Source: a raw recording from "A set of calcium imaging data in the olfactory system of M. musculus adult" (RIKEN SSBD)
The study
Two-photon GCaMP imaging of sensory neurons, their axon terminals in glomeruli, and mitral/tufted cells, comparing activity during nasal airflow and during odors at several dilutions.

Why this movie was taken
It is one trial of a concentration series that includes butyric acid and 'Hex' (hexanoic acid or hexanal) at 1:300 and 1:900, and a blank. This trial is Hex 1:900, inferred from the file label. The mouse is living and tracheotomized, with artificial sniffing at one cycle per 0.6 s (inferred). GCaMP3 (brighter when calcium rises) reports mitral/tufted cells, probably their dendrites in glomeruli. Both panels show the same 509 x 24 µm strip, 0.66 µm per pixel, enlarged 3x. Top: fluorescence in gray, fixed contrast, lightly smoothed. Bottom: dF/F against the mean of 48-53 s, 4 µm blur: black no change, red +30%, yellow +80%, white +150% or more, blue -25%, cyan -50%. The 207 frames, 0.106 s apart, each average 3 scans and cover 48.0-69.8 s of a 73 s recording. Odor times were not recorded; onset near 55 s is inferred from other trials in the series. There is no breathing trace and no motion or bleaching correction; detector offset is not subtracted.

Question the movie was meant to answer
Does fluorescence along the strip change around the presumed odor period, and if so where, when and in which direction?

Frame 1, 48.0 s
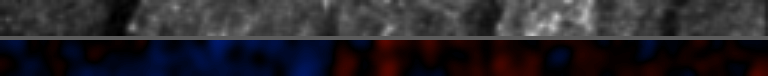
Mitral and tufted cells, the output neurons of the olfactory bulb, send tufts of dendrite into glomeruli, where axons of sensory neurons carrying the same odorant receptor release glutamate onto them. Periglomerular and short-axon cells add inhibition, so an odor can excite some glomeruli and suppress others. In other work, airflow alone also drives sensory neurons, through their mechanical sensitivity, so sniffing can pace this circuit without odor. Here the artificial sniff repeats every 0.6 s, and the trial asks whether dilute Hex, presumably arriving near 55 s, changes calcium beyond that ongoing activity.

The network is now in its presumed pre-odor state. GCaMP3 fills several mottled neuropil territories, roughly 60 to 130 µm long and split by dark gaps, which fits a row of glomeruli with vessels or unlabelled tissue between them. One territory is brightest, but that could reflect denser dendrites or stronger expression as easily as higher resting calcium. Calcium signal sits near its baseline: the longest territory is slightly below its own mean and its neighbor slightly above. Because that difference largely follows a territory border, it may reflect glomeruli at different points of ongoing or sniff-paced activity, though one frame cannot exclude noise or slight tissue movement.

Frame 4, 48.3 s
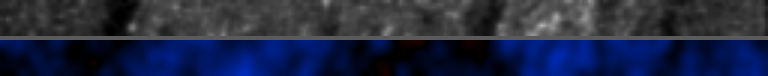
Mitral and tufted cell dendrites are losing calcium together in most glomerular territories, well before the presumed odor. GCaMP3 in the brightest territory slides over 0.3 s from about its mean to roughly 12% below it. The territories beyond it follow, to 8-10% below, and the longest one, already low, sinks to about 10% below. The intervening territory falls less, from slightly above its mean to near it, and its border with the brightest one stays sharp.

Half a sniff cycle has passed, so this is probably the falling phase of airflow-driven activity: sensory input wanes, dendrites fire less, and calcium is pumped out as GCaMP3 releases it. Glomeruli differing in sniff phase or drive would explain why the amounts differ. Local inhibition could steepen the fall but is not shown here. Dendritic texture stays in place, which argues against sideways movement, though a small focus shift remains possible. A rise within the next half cycle would support sniff pacing.

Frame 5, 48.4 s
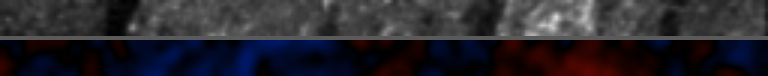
Mitral and tufted cell dendrites in the brightest territory are regaining calcium. GCaMP3 there climbs within about 0.1 s from some 12% below its mean to about 5% above it, in patches 10%, much faster than the preceding 0.3 s decline. The adjoining territory rises with it to just above its mean, and tissue farther along returns close to baseline. The longest territory recovers only partly and stays low, while the intervening one remains near its mean.

The rise falls within the predicted half cycle, so it supports sniff pacing, though one rebound does not establish a rhythm. A new airflow pulse probably made sensory axons release glutamate, and the dendrites' depolarization let calcium in faster than it can be cleared. Stronger or earlier airflow drive could explain why the brightest territory leads the longest. Its texture brightens in place, but the increase crosses a territory border, so a small focus shift could contribute.

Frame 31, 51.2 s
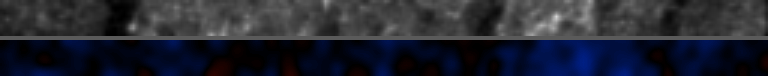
Mitral and tufted cell dendrites keep cycling around baseline, with no net change before the presumed odor. GCaMP3 in the brightest territory peaks 9-12% above its mean at 49.1, 49.7, 50.3 and 50.9 s and falls about 10% below it in between. The spacing is 0.6 s, the inferred sniff, so airflow pacing is now well supported. Its neighbor moves in step with it, while the intervening and outermost territories swing only a few percent.

The longest territory is not simply less driven, as the 48.4 s note allowed: at 49.8 s it rises as strongly as the brightest one. It is near or below baseline when the brightest is on its way up (48.4, 50.2 s), and slightly above when the brightest is already low (49.4 s). It therefore runs about 0.1 s later, probably through later sensory input or local inhibition. Such staggered timing argues against a uniform focus shift, though tilting tissue remains possible.

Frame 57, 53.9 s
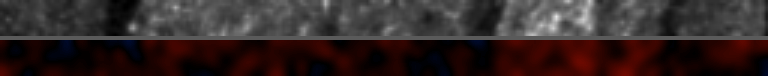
Mitral and tufted cell dendrites keep cycling with the airflow and still show no sustained shift before the presumed odor. In the brightest territory GCaMP3 peaks about 10% above its mean at 51.5, 52.1, 52.7, 53.3 and 53.9 s, one sniff apart, with a trough 10-12% below it before each. The rise takes about 0.2 s and the fall 0.3 s, consistent with brief calcium entry followed by somewhat slower clearance and indicator unbinding.

The delay proposed for the longest territory gains support. As each cycle rises (52.1, 53.9 s) the brightest territory is ahead; as it falls (51.6, 53.5 s) the longest matches or exceeds it, about 0.1 s behind. Sensory input probably reaches these glomeruli at different sniff phases; in other work, glutamate input to mitral/tufted dendrites starts at different latencies in different glomeruli [PMC8059884]. Local inhibition could also shape this. The intervening territory swings less, suggesting weaker airflow drive. The latest peak stays within the earlier range, so nothing yet suggests odor.

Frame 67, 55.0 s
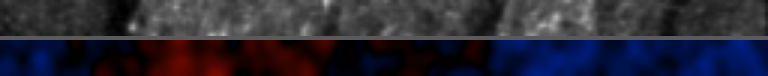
The longest glomerular territory is starting to depart from the airflow rhythm just as odor is presumed to arrive. Its mitral/tufted dendrites go from about 5% below baseline at 54.9 s to 6% above at 55.0 s, in patches 10%, while GCaMP3 in the brightest territory and those beyond it stays 7-9% below. The size is within its earlier range but the timing is not: at this sniff phase the longest territory is normally near its trough. Dilute Hex could be adding receptor input to this glomerulus, but one frame cannot exclude an irregular sniff response.

The brightest territory may be departing too. It peaks at 53.9 s (8% above) and 54.5-54.6 s (only 5%), then reaches 15% below at 54.9 s, slightly deeper than any earlier trough, and is still low at 55.0 s when it should be recovering. Its fall of about 20 points in 0.3 s is compatible with GCaMP3, whose signal decays with a time of about 0.2 s in beating heart cells [PMC4630588]. A change lasting through several sniffs would favor odor.

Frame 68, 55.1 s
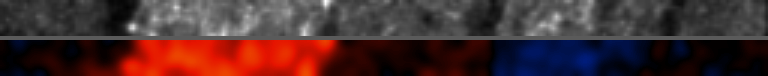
Mitral and tufted cell dendrites in the longest territory now take up calcium beyond anything their airflow rhythm produced, probably the first excitation by Hex. GCaMP3 there climbs in about 0.1 s from 6% to roughly 30% above baseline, in patches 40%. The rise fills the territory from the outer dark gap to the border with the intervening territory, which stays only slightly above its mean. Dendritic texture brightens in place, so tissue movement explains this poorly, and the 55.0 s departure looks real.

Such confinement fits one glomerulus whose receptor type binds Hex: its sensory axons release glutamate onto tufts that, in other work, share excitation through spillover and gap junctions. Meanwhile the brightest territory recovers only to about 7% below baseline, although its airflow peak was due about now and should have carried it well above. Lateral inhibition could be holding it down, but weaker sensory input or a late sniff response is equally possible. Persistence over several sniffs remains to be seen.

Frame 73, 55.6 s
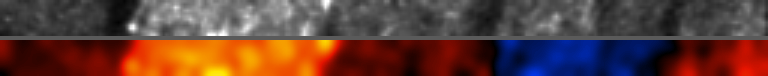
Hex now appears to drive the longest territory in sniff-timed pulses. Its mitral/tufted dendrites climb to about 57% above baseline by 55.3 s, sag to about 40% at 55.5 s, then rebound past 50% at 55.6 s. The two rises start about half a second apart, close to one sniff cycle, so each inhalation probably renews receptor input before calcium has cleared.

The other excited glomeruli join more weakly and at the same sniffs. The outermost, intervening and far-end territories each reach 9-10% above baseline at 55.2 s, fall back, then rise again at 55.6 s, to 10-11% in the first two and about 17% at the far end. Their receptors may bind Hex less strongly, with odor concentration still building.

The brightest territory stays 7-15% below baseline and its neighbor 3-11% below for the whole cycle, missing the peak due near 55.1 s. Lateral inhibition could cause this, but so could a loss of airflow-driven input: in other imaging, suppressed mitral/tufted calcium nearly always came with reduced glutamate release onto the same dendrites [PMC8059884].

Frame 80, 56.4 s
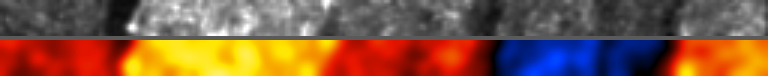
Hex excitation is now sustained across sniffs and is recruiting more glomeruli. Mitral/tufted dendrites in the longest territory peak near 70% above baseline at 55.8 s, sag to about 45-50% by 56.1 s, then approach 80% at 56.4 s. Peaks 0.6 s apart match the sniff, so calcium probably builds as each inhalation adds receptor input before the last has cleared.

The far-end territory follows in step, reaching about 50%. The intervening territory and the one beyond the outer dark gap reach roughly 25%, probably through weaker Hex binding as odor accumulates. The intervening rise includes a spot far from the longest territory, so stray fluorescence explains it poorly.

GCaMP3 in the territory brightest before odor drops to 15-19% below baseline, now deeper than its earlier troughs, and its neighbor to 8-12% below. Their airflow swing has shrunk from about 20 points to about 4. In a blank trial of this series the same territory also dims during this period, but by only about 7%, and it keeps its full pulses. The lost pulses therefore belong to Hex. Reduced sensory drive and lateral inhibition both remain possible. The artificial sniff presumably continues, so a swing this small also means tissue movement made little of the earlier cycle.

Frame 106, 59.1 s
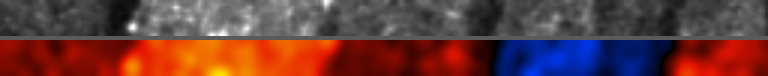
Hex excitation has reached a sniff-paced plateau, so the weaker state at 59.1 s is a trough between inhalations, not odor ending. Mitral/tufted dendrites in the longest territory swing between 45-60% above baseline (56.8, 57.3, 59.1 s) and 75-83% (57.0, 57.6, 58.2 s). The other excited territories fall to about 12-16%, or 22-35% at the far end, and recover each sniff.

The plateau is not quite steady. Peaks in the longest territory ease from about 83% at 57.0 s to 76% at 58.8 s, while those beyond the outer gap still grow, from 28% to nearly 40%. The strongest responder is therefore starting to adapt while a weaker one is still facilitating, a contrast that in other work is already present in the glutamate input [PMC8059884].

The longest territory still peaks last, just under 0.1 s after the other excited ones.

The formerly brightest territory stays 15-21% below baseline, with only a faint ripple of its airflow rhythm. That suits tonic inhibition or lost sensory drive, and it leaves little room for sniff-locked focus movement.

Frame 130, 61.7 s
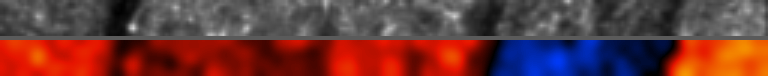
The most strongly excited glomerulus has abruptly lost its drive, while its weaker neighbors still fire with the sniff. Mitral/tufted dendrites in the longest territory had already been fading: their peaks slip from about 74% above baseline at 59.4 s to 68% at 60.1 s and 64% at 61.2 s, probably through adaptation. Then they fall through their usual trough level, near 38% at 61.5 s, and keep falling to about 15% at 61.7 s. The flanking territories are meanwhile climbing to about 26-32% and the far end to 47%, so airflow, and probably some Hex, still reaches the nose.

The longest territory normally turns upward less than 0.1 s after its neighbors, so its lag explains only part of this low. Odor may be ending, with this glomerulus losing input first; local inhibition could speed the fall. The weaker glomeruli outlasting it counts against my reading that they simply bind Hex less well.

The suppressed territory dips to 24% below baseline at 61.5 s and is about 16% below at 61.7 s, so its suppression does not lift at once when the longest territory falls.

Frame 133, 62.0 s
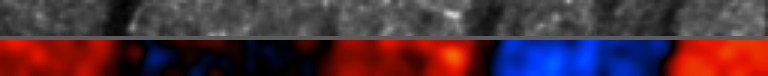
The strongest Hex glomerulus has fully lost its odor excitation and skipped a sniff pulse that its neighbors still received. GCaMP3 in the longest territory slides from about 15% above baseline at 61.7 s to 4% at 61.9 s and zero by 62.0 s, with patches 5% below. On the same sniff the flanking territories peak at about 33-37% at 61.8 s and the far end at 54%, as high as at any time during the odor, before falling to about 20% and 33%.

Counting 0.6 s cycles from its 61.2 s peak, the longest territory was due to be high at 61.9 s even with its lag, so this is a missing pulse and not a trough. Its receptor input probably ended while Hex still drove other glomeruli, or inhibition now vetoes the input; calcium alone cannot separate these.

The suppressed territory goes from about 16% below baseline at 61.8 s to 22% below, no deeper than its trough one sniff earlier. It stays low although the longest territory is silent, making that glomerulus an unlikely sole source of its inhibition.

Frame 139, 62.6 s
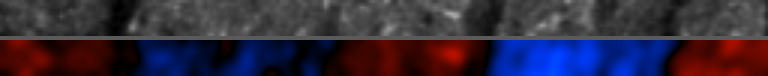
Hex drive is fading but still sniff-timed. Over one full cycle, the far-end mitral/tufted dendrites dip to about 20% above baseline at 62.1 s, peak near 38% at 62.3 s and fall to about 13% by 62.6 s; the flanking glomeruli follow, ending near 10%. The far-end peak is smaller than at 61.8 s, so each inhalation probably brings less residual odor.

GCaMP3 in the longest territory only returns from about 7% below baseline to near zero at 62.4 s, slightly after its neighbors' peak, then sinks again. Its lag survives but its Hex pulse does not, which fits lost receptor input or lasting inhibition.

The suppressed territory lifts from 23% below baseline at 62.1 s to about 13% below at 62.3 s, then falls to 21%. Its swing has roughly doubled from the small ripple seen during the odor, so airflow input is probably beginning to break through as Hex leaves. Its troughs are no shallower, and its suppression has not lifted.

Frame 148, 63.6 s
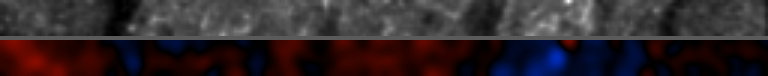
Hex excitation is draining away, and the airflow rhythm is re-emerging beneath it. Far-end mitral/tufted dendrites, long the strongest residual responders, reach only about 14% above baseline near 62.9 s, touch baseline at 63.2 s and barely rebound by 63.6 s. The other flanking glomeruli still pulse to 11-14%, then 7-11%, so residual odor, or odor plus airflow, probably lingers there.

The longest territory rises just above baseline at 63.0 and 63.6-63.7 s, one sniff apart, and falls 5-8% below in between. Its airflow rhythm is back, centered slightly below its pre-odor level, so any inhibition no longer vetoes its input; probably it simply lost Hex drive.

The suppressed territory rises to about 10% below baseline at 62.9 s, sinks to 21% below at 63.3 s, then returns to 6% below by 63.6 s. Each peak is higher than the last while the troughs barely move, so it is regaining its airflow pulse. It again leads the longest by about 0.1 s. A small bright process at its edge, already visible before odor, briefly exceeds its baseline at 63.6 s while most dendrites around it do not, so recovery may differ between dendrites.

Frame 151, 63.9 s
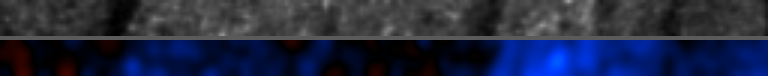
Mitral and tufted cell dendrites across the strip are sinking into another sniff trough, now with little Hex excitation left to hold most glomeruli above baseline. The far end, about at baseline at 63.6 s, falls first and reaches 8% below by 63.9 s, about as low as its pre-odor troughs. GCaMP3 beyond the outer dark gap drops from about 10% above to near baseline, so any residual drive there is also weakening.

The suppressed territory slides from 6% below baseline to 19% below, one cycle after its 63.3 s trough. The longest territory holds through 63.7 s, then falls to about 6% below, keeping its lag of about 0.1 s. That order fits sniff-phased input and calcium clearance better than one focus shift.

This trough of the suppressed territory is only slightly shallower than the last two, about 21% below, whereas its peaks have climbed from 13% to 10% to 6% below baseline. Its suppression is therefore lifting mainly as a returning airflow pulse, on a level that is still low. Weak remaining inhibition or reduced baseline drive could keep it there.

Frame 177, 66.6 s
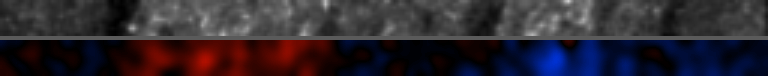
Mitral and tufted cell dendrites have largely returned to airflow-paced cycling, but glomeruli have not all returned to their old state. GCaMP3 in the longest territory peaks 8-9% above baseline at 64.8 and 65.4 s, 14% at 66.0 s and 11% at 66.6 s, with troughs 2-5% below. Hex excitation there has ended, and its airflow pulses are now somewhat larger than before odor, perhaps a rebound in sensory input or dendritic excitability.

The longest again lags by about 0.1 s: near 65.3 s the suppressed territory is at its highest and the outermost at about 7% above baseline, and the longest peaks just afterward. That points to differently timed sensory input rather than one shared shift.

The suppressed territory swings between 4-5% and 15-19% below baseline, about two thirds of its pre-odor swing, so airflow input reaches it against lingering inhibition or reduced drive. The far end, earlier excited by Hex, is low too: it peaks 2-4% below baseline, with a smaller swing than before. Uniform bleaching explains this poorly, because the longest and intervening territories show no comparable loss.

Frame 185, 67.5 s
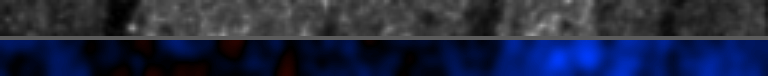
Mitral and tufted cell dendrites complete a full airflow cycle without odor, and the lag of the longest territory is plain within it. GCaMP3 there peaks 11% above baseline at 66.6 s, falls to 1-4% below by 66.9-67.0 s, and peaks near 10% again at 67.2 s, one sniff later. The suppressed territory recovers first, to about 4% below baseline by 67.1 s, then sinks to 16% below by 67.4 s while the longest is still slightly above. Staggered sensory input probably sets this order.

The bright process at the suppressed territory's edge pulses at the same moments as the dendrites around it but around a higher level. It was there before odor, and the tissue's texture stays in register, so it is more likely a dendrite with its own calcium level than tissue moving in and out of view.

The far end reaches no higher than about 5% below baseline even at its peak. Post-odor inhibition, reduced drive or slow focus drift could each cause this.

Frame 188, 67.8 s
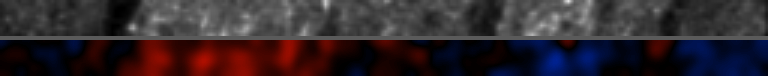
Mitral and tufted cell dendrites go through another airflow pulse, with the longest territory again rising last. The suppressed territory leaves its trough first, lifting from 16% below baseline at 67.5 s to 9% below at 67.6 s, as the intervening and outermost territories reach about baseline. GCaMP3 in the longest territory is still about 4% below baseline then, and climbs to 12% above by 67.8 s, 0.6 s after its last peak, when the suppressed territory is already past its own. The lag therefore appears on the rise as well as the fall, probably because sensory input reaches this glomerulus later in each sniff.

The bright process at the suppressed territory's edge is brightest at 67.7 s, together with that territory's peak, and fades as the longest territory peaks. A single shared tissue shift explains these separate times poorly.

The suppressed territory and the far end now peak 2-3% below baseline, whereas before odor they rose about 10% and 5% above it. Neither has regained its pre-odor level. Lingering inhibition, reduced drive or focus drift remain possible.

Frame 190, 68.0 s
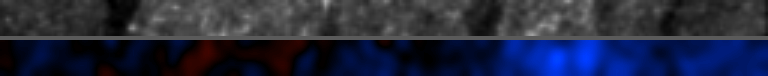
Mitral and tufted cell dendrites all along the strip are falling into the next airflow trough, and the longest territory is again the last to lose its calcium. GCaMP3 there drops from 12% above baseline at 67.8 s to about 7% at 67.9 s and is near baseline by 68.0 s, with a few patches still above. By then the suppressed territory has already reached 18% below, about as low as its trough one sniff earlier. The intervening territory slips just below baseline, and the far end sinks to 10% below.

The longest and suppressed territories each lose about 11-12 points in 0.2 s. That is compatible with fading sensory input read through GCaMP3, whose signal decays with a time of about 0.2 s in other excitable cells [PMC4630588], so tissue movement is not needed to explain the speed. A shared shift could explain the common fall, but not the longest territory's later peak. With its trough no shallower, the suppressed territory still shows no further recovery, whether from lingering inhibition, reduced drive or focus drift.

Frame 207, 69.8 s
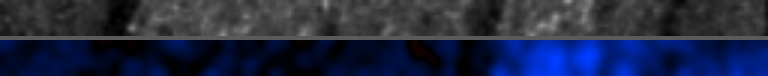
Mitral and tufted cell dendrites keep cycling with the airflow to the end of the movie, without returning Hex excitation. The suppressed territory reaches 18-19% below baseline at 68.0, 68.7, 69.3 and 69.8 s, about one sniff apart. GCaMP3 in the longest territory peaks 7-9% above at 68.5, 69.0 and 69.6 s. At 69.5 s, when the suppressed territory is highest, at 5% below, the longest is only slightly above baseline, so its lag persists.

The suppressed territory now swings about two thirds as widely as before odor, around a level some 11% lower, and the far end has shrunk in the same way. Airflow input still reaches both, but it is weaker or meets more inhibition. Slow focus drift could contribute, and it would also suit the edge process that stays relatively bright. Drift alone fits less well: the texture stays in register, the longest territory's swing has not shrunk, and the same late deficit follows Hex at 1:300 but is much smaller after a blank. A lasting after-effect of Hex, such as reduced sensory drive, is therefore more likely, though one trial cannot prove it.

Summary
Mitral and tufted cell dendrites receive sensory input in glomeruli, while local interneurons can inhibit neighboring ones. From 48 to 55 s, GCaMP3 cycled every 0.6 s, the inferred sniff, by about 10% around baseline in the brightest territory and less elsewhere, so airflow probably paced it. At 55.0-55.1 s the longest territory departed from this rhythm. It peaked near 80% above baseline from 56.4 s and pulsed once per sniff, its peaks easing to 64% by 61.2 s, probably as each inhalation renewed Hex input with some adaptation. The far end reached 50-55%, the intervening and outermost territories about 30-38%. The territory brightest before odor instead sat 15-24% below baseline, and its neighbor about 10%, with their airflow swing cut from about 20 points to about 4-5. Because the sniff presumably continued, this also shows that tissue movement made little of the earlier cycle. The longest territory collapsed between 61.2 and 62.0 s; the others faded in sniff-timed pulses until about 63.6 s. Airflow-like cycling then dominated to 69.8 s. The formerly brightest territory and far end stayed low with smaller pulses, while the longest pulsed slightly more than before. Percentages include detector offset, so they understate change, most in dim territories.

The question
Yes: fluorescence changes in both directions, at different places. Four territories rise: the longest at 55.0-55.1 s, the other three first weakly at 55.2 s and strongly over the next second; frames at 55.1, 56.4 and 59.1 s show the sustained increase. The formerly brightest territory and its neighbor fall from about 54.9 s and lose their pulses. At 61.7 s the longest territory has nearly lost its response, while its flanks, the far end and the suppressed territory still differ from baseline. By 63.9 s most excitation is gone. The excitation is answered clearly. A blank trial of the series shows no such rise, and Hex at 1:300 repeats the same pattern, which supports Hex as the cause although odor timing is inferred. The decrease is answered partly: the blank also dims the brightest territory, by about 7%, but keeps its pulses, so the depth is only partly due to odor while the lost pulses are.

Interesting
1. The longest glomerulus peaks about 0.1 s after the brightest one before and after odor, and just under 0.1 s after the other excited glomeruli during it. The same lag appears in the blank, so it belongs to the airflow response and not to Hex. Later sensory input is a likely cause, since glutamate input to mitral/tufted dendrites starts at different latencies in different glomeruli [PMC8059884]; local inhibition could add to it. Confident in the lag, less in its cause; faster imaging with a breathing trace and imaging of sensory axons would test it.

2. The strongest responder stops first, missing the pulse due at 61.9 s, while weaker ones give a full pulse at 61.8 s and fade over 1-2 s. Its receptors may release Hex faster or need more of it, or inhibition may end its response. Confident in the order, which Hex 1:300 repeats, unsure of the mechanism; imaging axon terminals, varying dilution and blocking GABA receptors would separate these.

3. One glomerulus and its neighbor nearly lose their airflow pulses during odor, then regain about two thirds of the swing around a lower level. Lateral inhibition could gate the airflow input, but in other imaging suppressed mitral/tufted calcium nearly always came with reduced glutamate input [PMC8059884], so weaker sensory drive is at least as likely. Confident in the lost pulses, weakly in either cause. The late deficit follows both Hex dilutions and is much smaller after the blank, which makes simple focus drift less likely but does not exclude it; imaging glutamate at these dendrites, a structural second marker, and silencing periglomerular or short-axon cells would test it.

